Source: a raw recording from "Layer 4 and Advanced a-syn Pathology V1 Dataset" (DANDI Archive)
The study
Alpha-synuclein preformed fibrils, which seed Lewy-like aggregates, were injected into mouse primary visual cortex (V1), and neuronal calcium was imaged there in vivo. The collection follows layer 4 activity (Scnn1a-Cre:GCaMP8s mice, 3-6 months after injection) and advanced pathology (Thy1-jRGECO1a mice, 11-13 months).

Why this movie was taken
It is one recording of many, a visual stimulation run (labelled DG, read as drifting gratings) in a live Scnn1a-Cre:GCaMP8s mouse 6 months after injection. The file does not say whether the mouse got fibrils or was a control, and stimulus times are not stored. Two-photon imaging of GCaMP8s, targeted mainly to layer 4 excitatory neurons; it brightens when they fire and does not label aggregates. Left: fluorescence, fixed contrast. Right: same field, dF/F above each pixel's 30th percentile, black 0% to white +105%; fine speckle is noise, embossed edges are tissue motion. Raw rate 10 Hz, 4 frames averaged per movie frame (0.4 s); 150 frames, 0-59.6 s, an excerpt (raw frames 199-798 of 1500). Frames rigidly aligned and smoothed; bleaching not corrected. Scale not recorded; the picture may be rotated or mirrored.

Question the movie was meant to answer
Which labelled neurons change in calcium signal during the run, when, and are any changes shared across the field?

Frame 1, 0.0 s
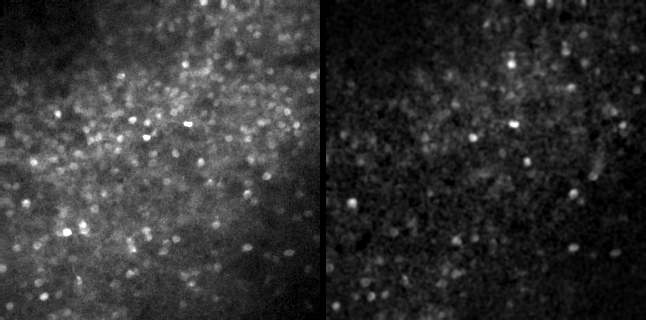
These layer 4 excitatory neurons of mouse V1 are the main cortical recipients of visual input from the thalamus, which they pass on to other layers, especially layer 2/3. When one fires, calcium enters through voltage-gated channels and binds GCaMP8s. The indicator brightens quickly, then dims as calcium is pumped out, so each signal reports recent spiking rather than single spikes. In other mouse V1 recordings, drifting gratings drive different neurons according to orientation and direction, while running and arousal can shift many together. The run asks which cells respond and whether they do so together; in the wider study, whether alpha-synuclein pathology alters this activity. This mouse's treatment is unknown, and aggregates are unlabelled.

The excerpt opens mid-run with the population sparsely active. Of the many labelled somata packed into a broad band, only a scattered minority stand well above their own low-fluorescence baseline, including a few strong ones near the centre of the field, and inactive neighbours lie between them. Several somata bright in raw fluorescence show little dF/F, so they probably hold more indicator or have a steadily high calcium level rather than a fresh transient. The diffuse glow between somata probably comes from neuropil and out-of-focus cells. One frame cannot tell whether a stimulus is driving the active cells.

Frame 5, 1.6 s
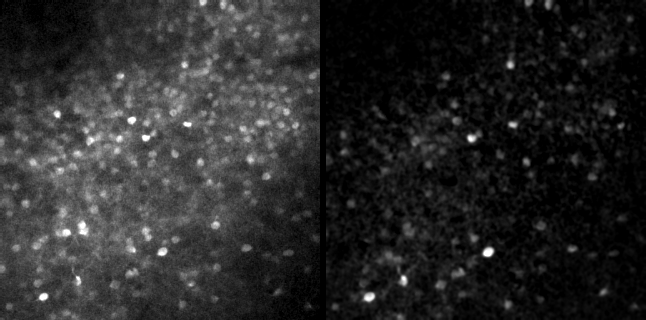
Active membership is turning over cell by cell, with neurons joining and leaving at different times rather than together. One neuron in the upper part of the band brightens by 0.4 s and fades over the next 1.2 s, the fast rise and slower decline expected of a brief burst followed by calcium clearance. Toward the lower part of the field, a previously quiet neuron switches on strongly between 0.8 and 1.2 s, and two more brighten sharply by 1.6 s, one with a thin process, probably a dendrite, extending from its soma.

Meanwhile, several neurons active at the start dim, including one near the left side, while a central soma stays high throughout, probably because it keeps firing. The three lower cells might share an input, but their onsets differ by a frame and their neighbours stay quiet, so a common stimulus is unproven. The diffuse signal is lower at 1.6 s, too briefly to call a shared drop.

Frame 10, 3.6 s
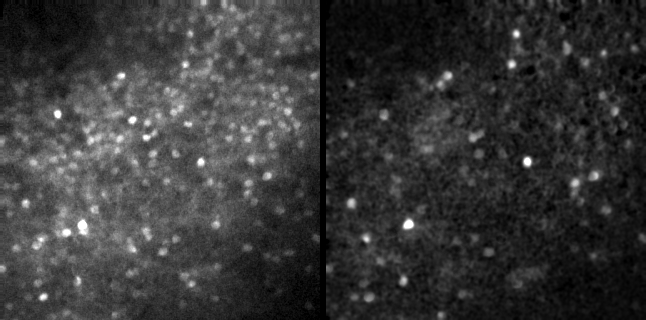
A new, partly overlapping set of neurons takes over, and this time several onsets cluster. Between 2.0 and 2.4 s, cells far apart in the field brighten: one in the lower left, one right of centre, a small group near the right side and one near the top. The first two stay bright through 3.6 s, probably through repeated firing, although the display ceiling could hide a decline. Near-coincident onsets in scattered cells would fit shared visual or arousal-related input reaching neurons with similar tuning, but most neighbours stay quiet and chance overlap remains possible.

The earlier lower group decays at different rates: its strongest cell falls mostly by 2.4 s, while the one with the process stays high until about 3.2 s. The persistent central soma also fades, so its firing has probably slowed.

Diffuse signal rises at 3.6 s, especially in the upper-left band, perhaps from neuropil activity, but simultaneous embossing at upper right suggests tissue motion may contribute.

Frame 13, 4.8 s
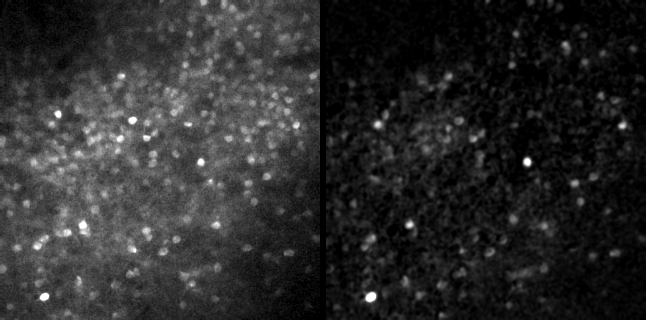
The cluster that switched on together at 2.0-2.4 s now comes apart, so any shared input did not hold its cells active for the same time. The neuron right of centre stays at or near the display ceiling through 4.8 s, probably because it keeps firing. The strong lower-left cell holds until 4.4 s and begins to fade by 4.8 s, and the pair near the right side and two cells near the top also dim as calcium is cleared.

Further activity arrives one cell at a time. A neuron at the right margin of the band switches on at 4.0 s and stays bright, and a lower-left pair peaks at 4.4 s and fades. The neuron near the lower-left corner, one of the cells already active at 1.6-2.8 s, has dimmed by 4.0 s and then fires again, building from 4.4 s to a very strong signal at 4.8 s. Staggered onsets argue against a single population-wide event.

The diffuse rise largely subsides by 4.8 s. Embossing was strongest at 4.0 s, so motion probably contributed, though a faint patch persists in the left part of the band, perhaps local neuropil activity.

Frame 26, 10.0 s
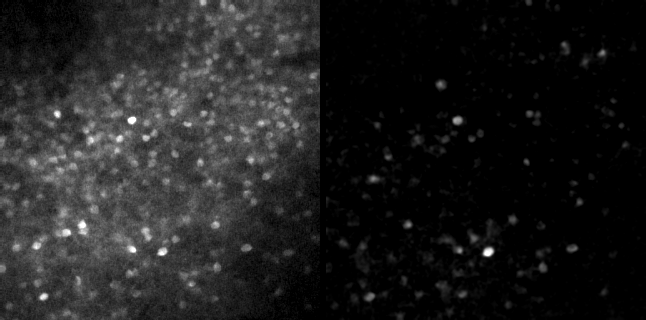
Activity stays sparse, but two neurons now visibly repeat. The soma in the lower centre that burst at 1.2-1.6 s fires again at 5.2-5.6 s, falls low from 6.4 to 8.4 s, and is strong a third time from 8.8 to 10.0 s. Three bursts about 4 s apart, with calcium largely cleared between them, would fit a regularly returning stimulus, though spontaneous firing is not excluded. The lower-left-corner neuron fades from its 4.8-5.6 s peak to about half by 8.0 s, then brightens again at 8.4-9.2 s.

The neuron right of centre stays high to 8.4 s, then is nearly dark by 10.0 s, so its prolonged firing has probably stopped. Elsewhere, neighbours take turns: near the right side one cell peaks at 7.2 s and an adjacent one at 8.4 s. Several lower-left cells brighten at 6.4-7.2 s within a local diffuse patch, perhaps shared local input.

Field-wide diffuse signal is low at 5.6 s, higher at 7.2-8.4 s, and low again at 8.8 and 10.0 s. With the 2.0 s dip, this hints at a roughly 4 s shared rhythm in the neuropil, but tissue motion could contribute.

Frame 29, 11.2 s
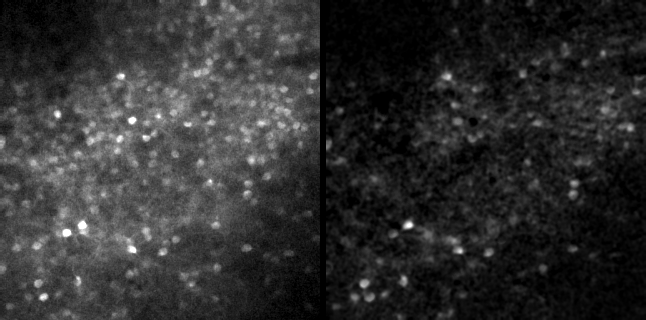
Diffuse fluorescence across the labelled band passes from a trough to a shared rise: it is almost absent at 10.4 s, returns at 10.8 s and is stronger at 11.2 s. This continues the roughly 4 s alternation, strengthening the case for recurring input to the neuropil, perhaps from a repeating stimulus or arousal. Fine streaking at upper right suggests some tissue motion. A few round somata look darker than their surroundings at 11.2 s, but they have not dimmed in raw fluorescence, so they are probably quiet cells within brightening neuropil.

Several neurons switch on as it rises. Two lower-left cells brighten at 10.8 s; one strengthens by 11.2 s while the other fades slightly. A small group near the lower-left corner builds over the same period, and an upper-band neuron appears at 11.2 s. On the right, the lower of two adjacent cells leads the upper by about a frame.

The repeating lower-centre neuron meanwhile fades, consistent with its third burst ending. The shared rise therefore recruits only some cells.

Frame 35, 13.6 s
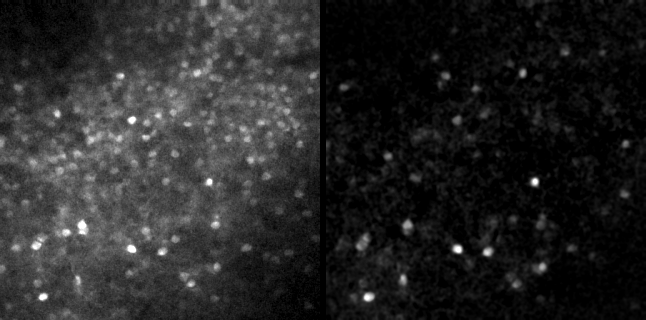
The shared neuropil signal wanes again while individual neurons run on their own schedules. Diffuse fluorescence persists through 12.4 s, then falls to a shallow trough by 13.6 s, keeping the roughly 4 s spacing. Embossing is clear at 11.6-12.0 s but weakens before the fall is complete, so lateral motion alone is an unlikely cause; a focus shift remains possible.

A second neuron right of centre, just below the one that was active until 8.4 s, switches on at 11.6 s and stays near the display ceiling through the trough, probably by continued firing; its earlier neighbour stays dark. The lower-centre neuron bursts for a fourth time at 12.8-13.6 s, again about 4 s after its last onset. Four regularly spaced bursts make a recurring timed input, such as a repeating stimulus, more likely than chance firing. The lower-left-corner neuron is less regular, flaring at 11.6 s, fading, then surging at 13.2 s.

Others respond briefly: an upper-band neuron peaks at 12.0-12.4 s and fades, and the right-hand pair dims by 12.4 s. Somatic firing therefore does not simply follow the diffuse signal.

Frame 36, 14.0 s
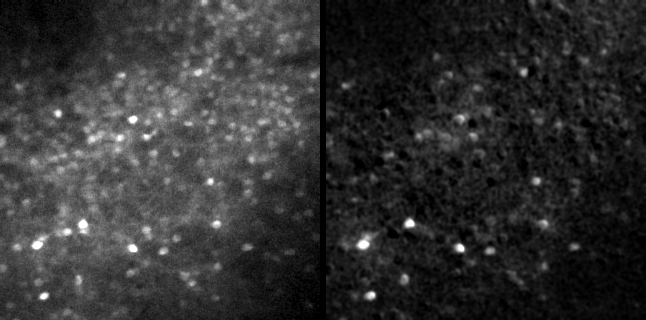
The diffuse signal rises again across the labelled band within one 0.4 s step, keeping the roughly 4 s alternation, but this time the tissue clearly moves with it. Many somata show a bright crescent on one side and a dark hollow beside it, the mark of displacement rather than a calcium change. Embossing also accompanied the rises near 4 and 11 s, yet the tissue was displaced almost as far at 6.0 and 9.6 s without a comparable rise, so lateral motion alone is unlikely to set the rhythm. If the mouse is moving, arousal could also raise neuropil activity, and this frame cannot separate the two.

A few changes stand out beyond the shift. A lower-left neuron brightens strongly in raw fluorescence as well as dF/F, so it has probably fired a burst. The second neuron right of centre drops from the display ceiling, perhaps as its firing ends, though a focus change could mimic this. Lower-centre activity remains strong.

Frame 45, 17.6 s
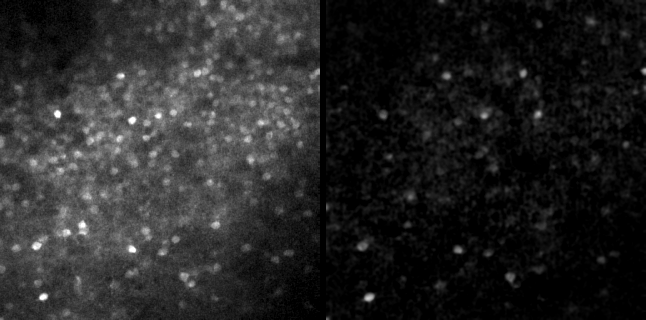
Diffuse signal completes another rise and fall, as activity passes from the lower-left neurons to cells in the upper band. The glow is still raised at 15.2 s, when embossing eases, so lateral displacement alone does not explain it. By 17.6 s it has fallen low again, about 4 s after the last trough. A neuropil contribution is plausible, but raw somata blur at 16.0-16.4 s, so a focus change remains possible.

The second neuron right of centre has faded by 15.2 s, so its firing probably stopped. Two strong lower-left neurons stay active to 15.2 s, then fall sharply by 16.0 s. Motion probably exaggerates this drop, but both are still weak once the tissue settles, consistent with calcium clearance.

A central upper-band neuron brightens from 15.2 s, an upper-left one at 16.4 s and another to the right by 17.6 s. The lower-left-corner neuron dims at 15.2 s but recovers by 17.6 s, about 4 s after its 13.2 s surge.

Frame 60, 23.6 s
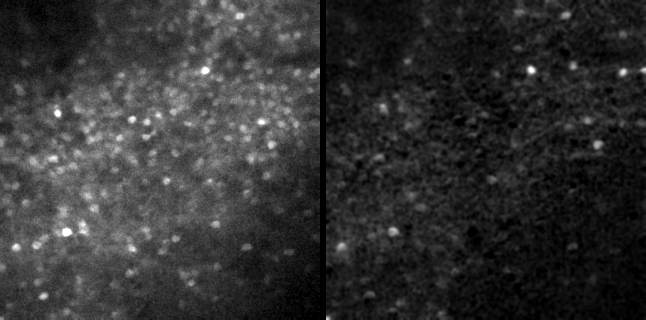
The neuropil-like signal completes another cycle while firing passes to new neurons. The trough bottoms at 18.4 s; signal returns by 19.6 s, falls again by 21.6-22.4 s and is back at 23.6 s. At 18.4 s even scattered active somata lose signal together with nearly all the background. The background falls by about 23% and labelled somata by about 18%, as expected if much of the loss is neuropil glow overlying the cells, but so uniform a drop leaves a focus or field-wide brightness change possible. At 23.6 s the glow reaches the sparsely labelled upper-left area, supporting that caution.

Somata still follow separate courses. The lower-left-corner neuron fades by 19.6 s as an upper-band neuron and a lower-left cell switch on. Both weaken and strengthen again by 23.6 s, suggesting two bursts about 4 s apart, although the shared fluctuation could shape their timing. Two left-band neurons peak at 20.4 s and the repeating lower-centre neuron at 20.8 s, about 8 s after its last burst, whereas a neuron near the top is strongest at 21.2-21.6 s, into the trough. That timing argues for real, individual firing.

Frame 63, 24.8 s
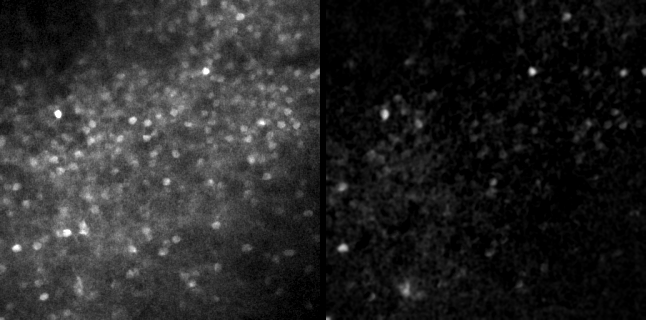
The shared glow falls unevenly, and a few neurons take over against it. By 24.8 s it has nearly gone from the right side of the band but persists in the lower left. A single field-wide brightness change would not leave that difference, so regional neuropil activity is plausible, though a tilted focus shift could also do it. The streaking at 23.6 s has largely cleared by 24.4 s, before the right side reaches its lowest.

A left-band neuron builds from 24.0 s and is strong in raw fluorescence too, probably from a fresh burst. Two adjacent central spots peak at 24.0-24.4 s and fade together. A lower-left-edge neuron dips, then brightens again at 24.8 s, as a cell with a fuzzy halo, perhaps its processes, appears below and to its right.

The upper-band neuron fades only slowly, losing about a quarter of its signal by 24.8 s, so it is probably still firing at a lower rate. By contrast, a right-side cell and a lower-left cell drop sharply by 24.0 s, consistent with calcium clearance, although settling tissue may exaggerate the speed.

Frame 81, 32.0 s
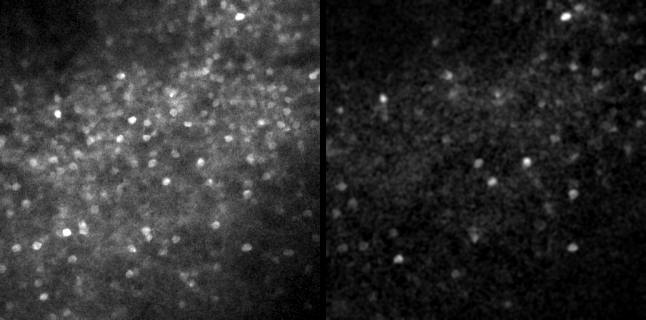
Two nearby central neurons fire strongly and outlast a full cycle of the shared signal. Both jump at 26.4 s. The lower holds the display ceiling until about 28.4 s while the upper fades sooner, so an identical drive is unlikely. Both dip when the background almost vanishes at 29.6 s, 3.6 s after the previous low, then brighten again at 30.0-30.4 s, about 4 s after their first onset and by more than the background recovers, as a second burst would. Embossing at 28.4 s leaves motion or focus as partial causes of the shared fluctuation.

Other neurons return at the same interval. A right-side cell is active at 26.4-27.6 s, dark at 29.6 s and stronger at 30.4-30.8 s. The lower-left cell that peaked at 19.6 and 23.6 s fires again at 26.4-27.2 and 30.4-30.8 s. The repeating lower-centre neuron bursts at 28.8-29.6 s, 8 s after its 20.8 s burst. Such regular returns in separate cells probably reflect a recurring timed input, such as the visual stimulus.

The earlier upper-band neuron falls silent by 28.4 s. A neuron near the top surges by 29.2 s, against the falling glow, and stays strong through 32.0 s. In the left band, the long-active neuron weakens as its upper neighbour brightens, so adjacent cells remain independently active.

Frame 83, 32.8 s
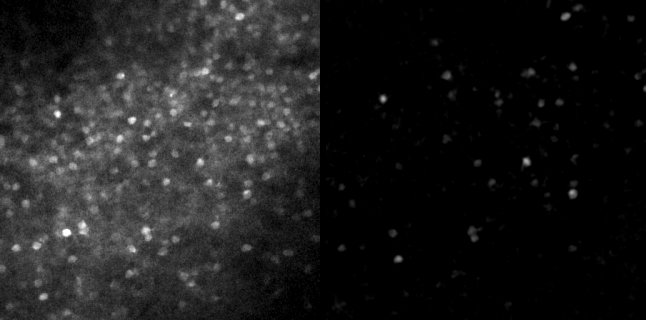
Two individual declines come first, followed by a field-wide fall. By 32.4 s the two central neurons that outlasted the previous trough have dimmed sharply, while the neuron to their right stays bright. Their firing has therefore probably stopped, and calcium is being cleared. A lower-right neuron drops just as fast, and the one near the top fades over both steps.

Meanwhile, other cells gain against the falling background: a lower-left neuron flares at 32.4 s, a lower-centre group strengthens, and a small upper-band group appears and remains visible at 32.8 s, as would fit fresh firing.

Between 32.4 and 32.8 s the diffuse signal almost vanishes. This is 3.2 s after the last low and the signal may still be falling, so it remains compatible with a spacing of roughly 4 s. Many active somata lose signal in the same step. Embossing is slight and raw somata stay distinct, making large lateral motion unlikely; reduced neuropil activity, a small focus shift or a brightness change could each contribute.

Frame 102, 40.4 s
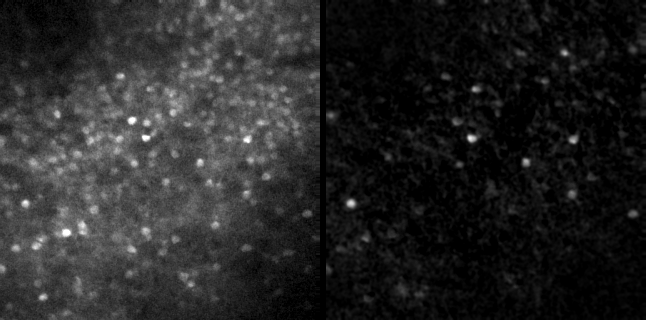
Activity re-forms after the trough, and several neurons fire more than once at intervals of about 4 s. The field-wide low continues to 34.0 s. At 34.4 s two lower-left neurons switch on together, one of them the lower-left cell seen repeating earlier, and a third near the left edge follows by 35.2 s, perhaps through shared input. They then diverge. The first two are nearly dark by 36.8 s; one is strong again at 38.4 s and the other only weakly. The third fades and returns strongly at 39.6-40.4 s.

A central neuron surges to the display ceiling at 35.6 s, weakens by 39.2 s and recovers by 40.4 s. A right-side neuron brightens at 36.4 s, is almost dark at 39.2 s and returns at 40.4 s. Second bursts about 4 s after the first, in separate cells, fit a recurring timed input. The neuron right of centre stays active throughout, including the trough, while the left-band pair fades after 35.2 s.

Diffuse signal falls again at 38.0 s, about 4 s after the last low, but lingers in the lower left, so regional neuropil activity remains plausible. Smeared somata at 39.2 s and streaking at 40.4 s mean motion or focus may exaggerate the central neuron's dip and the latest rise.

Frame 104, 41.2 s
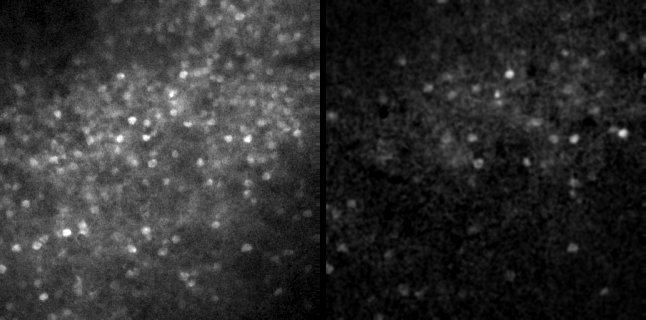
Several neurons switch on together as the shared neuropil-like signal briefly rises. Diffuse signal stays low at 40.4-40.8 s, then increases across the upper and middle band within one 0.4 s step, and about half as much in the lower field. That unevenness would fit regional input more than a field-wide brightness change. The somata stay well aligned with the preceding frames, so lateral motion is an unlikely cause. The few dark hollows have not lost raw fluorescence, as expected of quiet cells within brightening neuropil.

The right-margin neuron is the firmest new responder: it appears faintly at 40.8 s, before the shared rise, then strengthens. An upper-band neuron and a smaller one below it appear strongly at 41.2 s, by far more than the diffuse rise. Another emerges in the centre as a ring, as expected when GCaMP8s fills the cytoplasm but is largely excluded from the nucleus; it lies where the upper of the two central neurons fired at 26-31 s.

The left-edge and central neurons fade from 40.4 s, before the rise, so their bursts have probably ended. The right-side neuron stays active, probably through continued firing.

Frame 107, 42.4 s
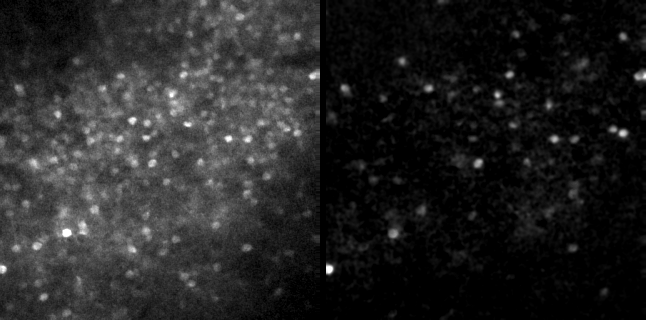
The diffuse signal collapses while somatic firing continues, so the two separate clearly here. The rise at 41.2 s is mostly gone by 41.6 s, so it was a sub-second event: brief synchronous neuropil activity, or a transient brightness change. The upper-band neuron and the smaller one below it stay bright through 42.4 s, however, which supports genuine firing in both.

The central ring-like neuron strengthens and fills in by 41.6 s, perhaps from further calcium entry or a better-focused soma, then weakens at 42.4 s. In the right-of-centre pair, the left cell overtakes its neighbour at 41.6 s, so adjacent neurons again follow different courses.

New recruits arrive in sequence. A cell beside the right-margin neuron strengthens from 41.6 s, one at the upper-right edge surges at 42.0 s, and one at the lower-left edge climbs to the display ceiling at 42.4 s. The last two brighten in raw fluorescence as well, as expected of fresh bursts.

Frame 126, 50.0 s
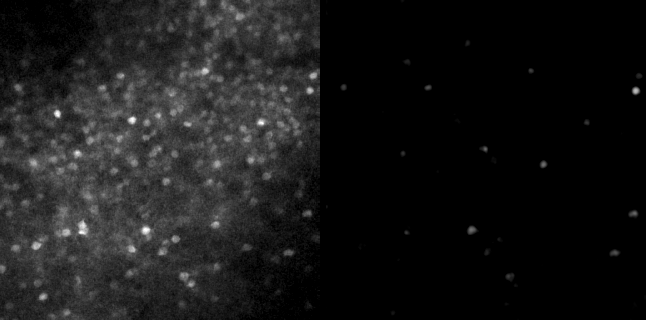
The shared signal completes two more cycles, ending in one of the excerpt's deepest troughs, while firing passes from the lower left to the right side and lower centre. The central ring-like neuron is dark by 43.6 s. A lower-left neuron peaks at 43.6 s and its right-hand neighbour at 44.8 s. Both are near baseline by 46.4 s, consistent with separate bursts and calcium clearance.

By 46.4 s a neuron near the right margin and one right of centre are strong despite low background, and both remain visible through 50.0 s, probably by continued firing. A lower-centre pair is strongest at 47.6-48.8 s; another lower-centre neuron and one at lower right appear by 48.8 s and persist.

Diffuse lows at 42.4, 46.4 and 50.0 s keep the roughly 4 s spacing. Blur at 44.8 s and streaking at 47.6 s again implicate movement. At 50.0 s raw somata stay distinct, but even active cells dim along with the background, so a focus or brightness change probably adds to any neuropil decrease.

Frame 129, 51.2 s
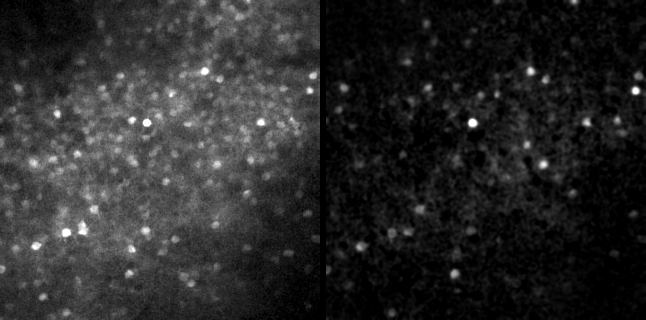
A central neuron fires what is probably a strong burst as the field leaves its trough. It is dark at 50.0 s, visible at 50.4 s and at the display ceiling by 50.8-51.2 s. Its raw fluorescence climbs just as steeply while its neighbours change little, so the rise is too large and local for the shared fluctuation to explain.

Other cells join more weakly: an upper-band neuron strengthens from 50.4 s and a neighbour appears by 50.8 s, as do a lower-left and a lower-centre neuron. The lower-centre neuron active since 48.8 s and two cells toward the right side and lower right fade against the rising background, as expected if their firing has slowed and calcium is being cleared.

The diffuse signal returns over three steps, strongest in the middle of the band. Dark hollows appear where somata hold steady in raw fluorescence while the tissue around them brightens, as expected of quiet cells within more active neuropil, although a small focus shift is not excluded.

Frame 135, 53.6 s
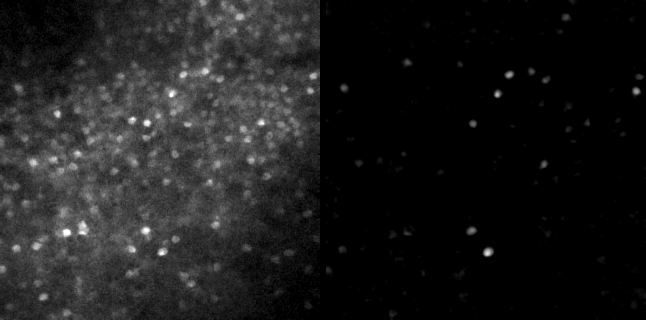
Firing passes from the central neuron to upper-band and lower-field cells as the diffuse signal drains away. The central neuron dims from 52.0 s and is weak by 53.6 s, gradually enough that its firing probably tapers off while calcium is cleared. A lower-left neuron, the cell that has repeated through the excerpt, flares at 51.6 s, reaches the display ceiling at 52.0 s and has almost faded by 53.2 s, while two upper-band neurons that strengthen between 51.6 and 52.4 s remain visible, probably through continued firing.

In the lower centre, three close neighbours peak in turn, at 51.6-52.0, 52.4 and 52.8 s. The last is the lower-centre neuron that burst repeatedly earlier; it jumps from near-dark within one step, against the falling background and in raw fluorescence too, so it almost certainly fired again. The order need not mean one cell drives the next; separately timed inputs would look the same.

Diffuse signal falls gradually to a deep trough at 53.6 s, 3.6 s after the last. Embossing is slight, but surviving active cells dim as well, so a focus or brightness change may add to reduced neuropil activity.

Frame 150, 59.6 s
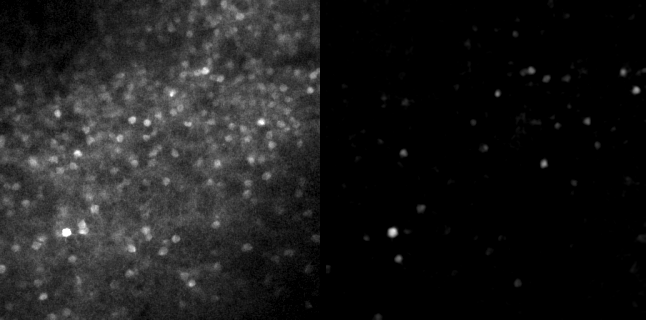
Several separated neurons respond together before firing passes to the lower left. Between 54.4 and 55.6 s, an upper-band neuron and a left-band neuron switch on from near baseline while the right-of-centre neuron strengthens. Shared input is possible, but they outlast the diffuse rise, staying bright at 57.6 s and weakening only by 59.6 s, probably after continued firing. The two lower-centre bursts have meanwhile decayed, consistent with calcium clearance.

In the lower left, the right member of an adjacent pair stands out at 57.2-57.6 s. The left one, the repeating lower-left neuron, fires moderately at 55.2 s and surges at 58.8-59.2 s, in raw fluorescence too, as a cell below appears. The surge accompanies the diffuse rise but is far larger, so a fresh burst is likely, and its last three bursts lie about 3.5 s apart.

Diffuse signal peaks near 55.2 and 58.8 s, with a low at 57.6 s, 4 s after the previous one, so the shared rhythm continues; an additional low falls at 59.6 s. The excerpt thus ends with sparse, individually timed firing under a shared fluctuation of about 4 s, which would fit a repeating stimulus but cannot be assigned to particular gratings without stimulus times.

